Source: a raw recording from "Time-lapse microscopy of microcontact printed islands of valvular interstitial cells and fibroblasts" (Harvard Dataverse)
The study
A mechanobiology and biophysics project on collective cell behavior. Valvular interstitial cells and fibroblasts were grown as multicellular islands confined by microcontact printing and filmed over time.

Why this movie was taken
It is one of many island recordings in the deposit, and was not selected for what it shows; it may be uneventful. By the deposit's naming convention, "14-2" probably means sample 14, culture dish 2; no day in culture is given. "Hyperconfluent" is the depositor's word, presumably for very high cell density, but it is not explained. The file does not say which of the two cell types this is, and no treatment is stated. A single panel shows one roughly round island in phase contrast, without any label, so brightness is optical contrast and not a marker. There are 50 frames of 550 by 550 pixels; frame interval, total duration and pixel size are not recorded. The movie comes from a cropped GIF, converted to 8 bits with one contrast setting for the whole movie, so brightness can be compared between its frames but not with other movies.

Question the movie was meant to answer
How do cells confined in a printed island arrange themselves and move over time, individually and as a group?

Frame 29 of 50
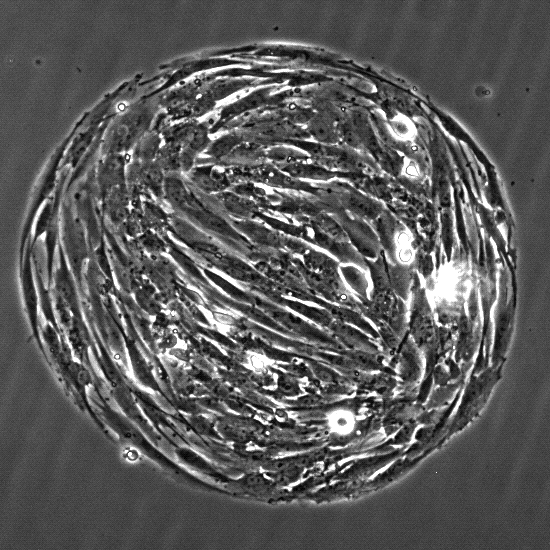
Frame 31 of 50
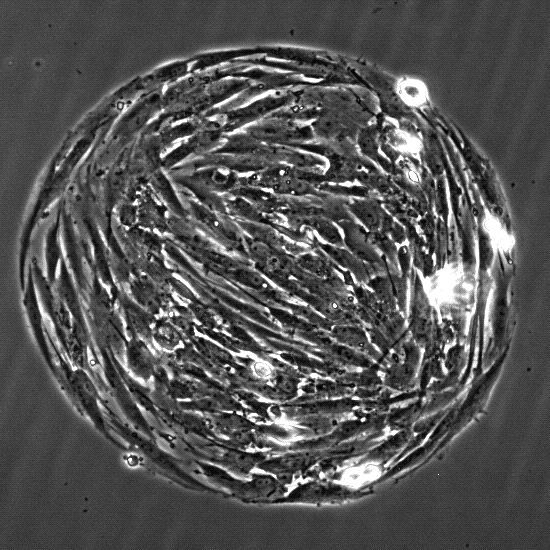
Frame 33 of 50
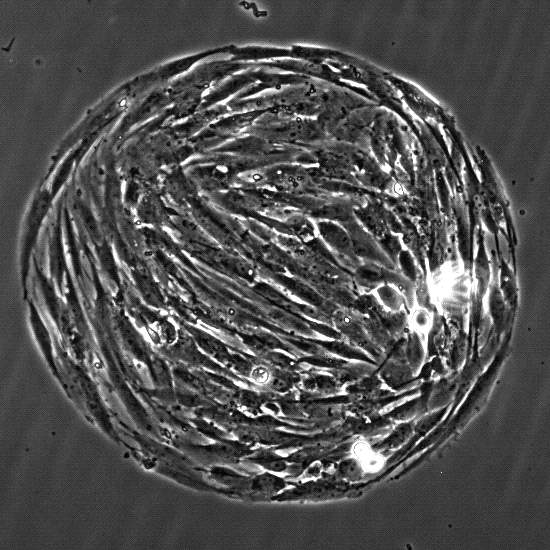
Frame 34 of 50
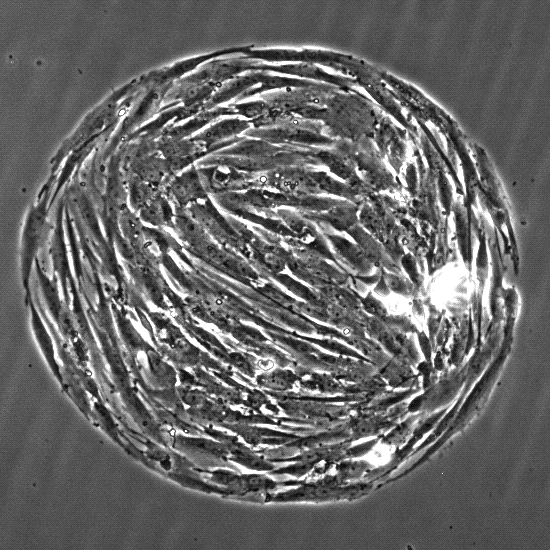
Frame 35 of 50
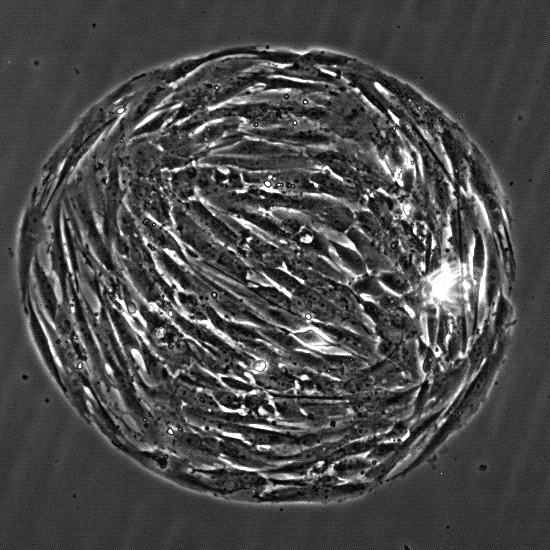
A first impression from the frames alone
The core array withdraws from its lower right convergence point, and broad, flat cells occupy the vacated area. The notes say this zone mostly holds its place, but the cell tips do not. In frame 27 spindle cells taper to a sharp point against the rim seam. From about frame 29, and clearly by frames 36 to 45, the tips end farther toward the island centre. By eye the retreat is about a quarter of the island radius, more than the sixth reported for rim creep. Broad, weakly aligned cells fill the gap. This may be a defect core losing its spindle order and widening, or the core shortening under contraction while neighbours spread into the space. In active nematic theory, tail-ward motion of a +1/2 defect is the contractile sense; applying that here is a guess, because the left zone does not retreat in the same way.

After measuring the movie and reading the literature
Cell tips pull back from a fixed defect
In one island of spindle-shaped cells, the ends of part of the central bundle drew back by about a quarter of the island's radius from a spot where cell directions clash, while the clash point itself did not follow until the last five frames; swings of similar size occur at other such spots.

The tests that would settle cause could not be run: no myosin inhibition, depth, nuclear label or longer recording exists. Two tests came out against a special event: similar swings occur at other cores, and disorder also grows in discs away from cores.

Spindle-shaped cells in a printed disc lie along its rim, which forces two comet-shaped (+1/2) clashes of direction. This island has one at upper left and one at lower right. The reader reported that the central array withdraws from the lower right one and that broad, flat cells fill the space.

One withdrawal, at one core of one island, is real. The end of the aligned array fell by 65 px, 0.27 of the radius, between frames 26-29 and 46-50, and a second measure from a fixed point agrees (14 to 78 px). The same cell tip is followed only in about frames 37-41, so replacement of tips cannot be excluded. Disorder around the core rose from 0.25 to 0.59. The flatness of the cells was seen, not measured.

The clash point did not follow at first. In frames 26-45 it drifted slightly outward, with 11-13 px scatter, while the array end retreated at 2.3 px per frame; in frames 46-50 it did shift inward. The upper flank of the array advanced meanwhile, then fell back, and the array had advanced before it withdrew. The left core also shifted inward and its gap grew, contrary to the reader.

At all 4 cores measured in 2 islands the gap both rose (38-94 px) and fell (28-136 px); in island_3 part of this is core motion. The best reading is therefore a slow local fluctuation, about 60%. Contraction, layering and uniform inflow remain rivals. Inward flow at the core is no stronger than elsewhere.

Could processing have produced it? Focus jumps between frames 25 and 26, but the retreat develops within the sharp frames. The whole movie was used, with a single contrast. Frames were registered (drift about 7 px) and the heaped mass stays within a few px. Averaging over strips hides that flanks differ, and the loosest threshold with the widest window weakens the trend or nearly removes it. Phase contrast projects overlapping layers into one image, so layering could look like lost order.

The nearest paper opened is PMC10019763, on stationary +1/2 defects that form crossed layers; the two-defect layout is known (PMC8767198). The source paper could not be read. What is left as new is one time course.

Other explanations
Tests needed and not possible here: myosin inhibition or traction for contraction; a z-stack for layering; nuclear labels for density and flatness; longer recording for recovery.
(a) Contraction of the array or tail-ward defect motion, about 14%. For: tip patch moves about 5-6 px/frame inward in frames 37-40; near-tip flow -2.7 px/frame along the axis in 27-37 (15); the core does shift inward in 46-50 (37). Against: core slope is not inward in 26-45 (37); radial inflow at its sector, -1.1 +/- 0.4, is not above other sectors (24); near-tip flow is about zero in 44-50 (15) while the edge falls fastest; forward and reverse flow agree only at r=0.63 (20).
(b) Uniform inward flow, about 8%. For: inward apparent flow in nearly all sectors (24). Against: about 0.9 px/frame gives about 22 px in 24 frames, a third of the retreat (inference); the edge advanced in frames 6-29 under similar flow.
(c) Local layering at a stationary +1/2 core, about 14%. For: thin dark spindles across the gap or array in frames 31-33, 39, 42-48 (12, 24); heaped mass beside it. Against: no depth information; no head inflow above background (24).
(d) Measurement artefact, about 4%: see report.

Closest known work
Nearest: PMC10019763 (opened by passages): stationary +1/2 defects in contractile spindle-cell sheets, head cells converge and layer crosswise. Same: slow core, spindle cells, crossing spindles. Differs: open myoblast sheets, core densifies; here array ends withdraw and order falls.
PMC8767198 (opened, 31): two +1/2 defects in a disc of spindle cells, elastic position 5^-1/4 R (citing Duclos et al.). Same: layout. Differs: static theory.
PMC8337086 (opened, 35): inward motion and often higher density at +1/2 defects moving about 1 um/h. Differs: open mesothelium, no tip withdrawal.
PMC10372565 (opened, 21): fibroblasts at imposed +1 cores may be elongated or isotropic. Differs: +1, ridges.
PMC8478414 (opened, 22): confined fibroblasts become compact and radial at the rim. Differs: rim here stays tangential.
Left as new: only the time course of one withdrawal from a lagging core.

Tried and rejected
Contractile inflow at both defect heads: sector analysis shows similar inward motion almost everywhere (24), dropped. Long tip tracks: patch sizes disagree before frame 37 and after 41 (29). Bright-edge density as proxy for flat cells: no clear trend (14). Mid strip alone at frames 36-40 falls to 92 px at some settings (34, threshold break), not used alone. Debris as drift reference was lost late (20). Core widening as a core-specific sign: control discs away from cores also widen (37), so dropped as specific evidence. Divisions near the gap were seen but not counted.

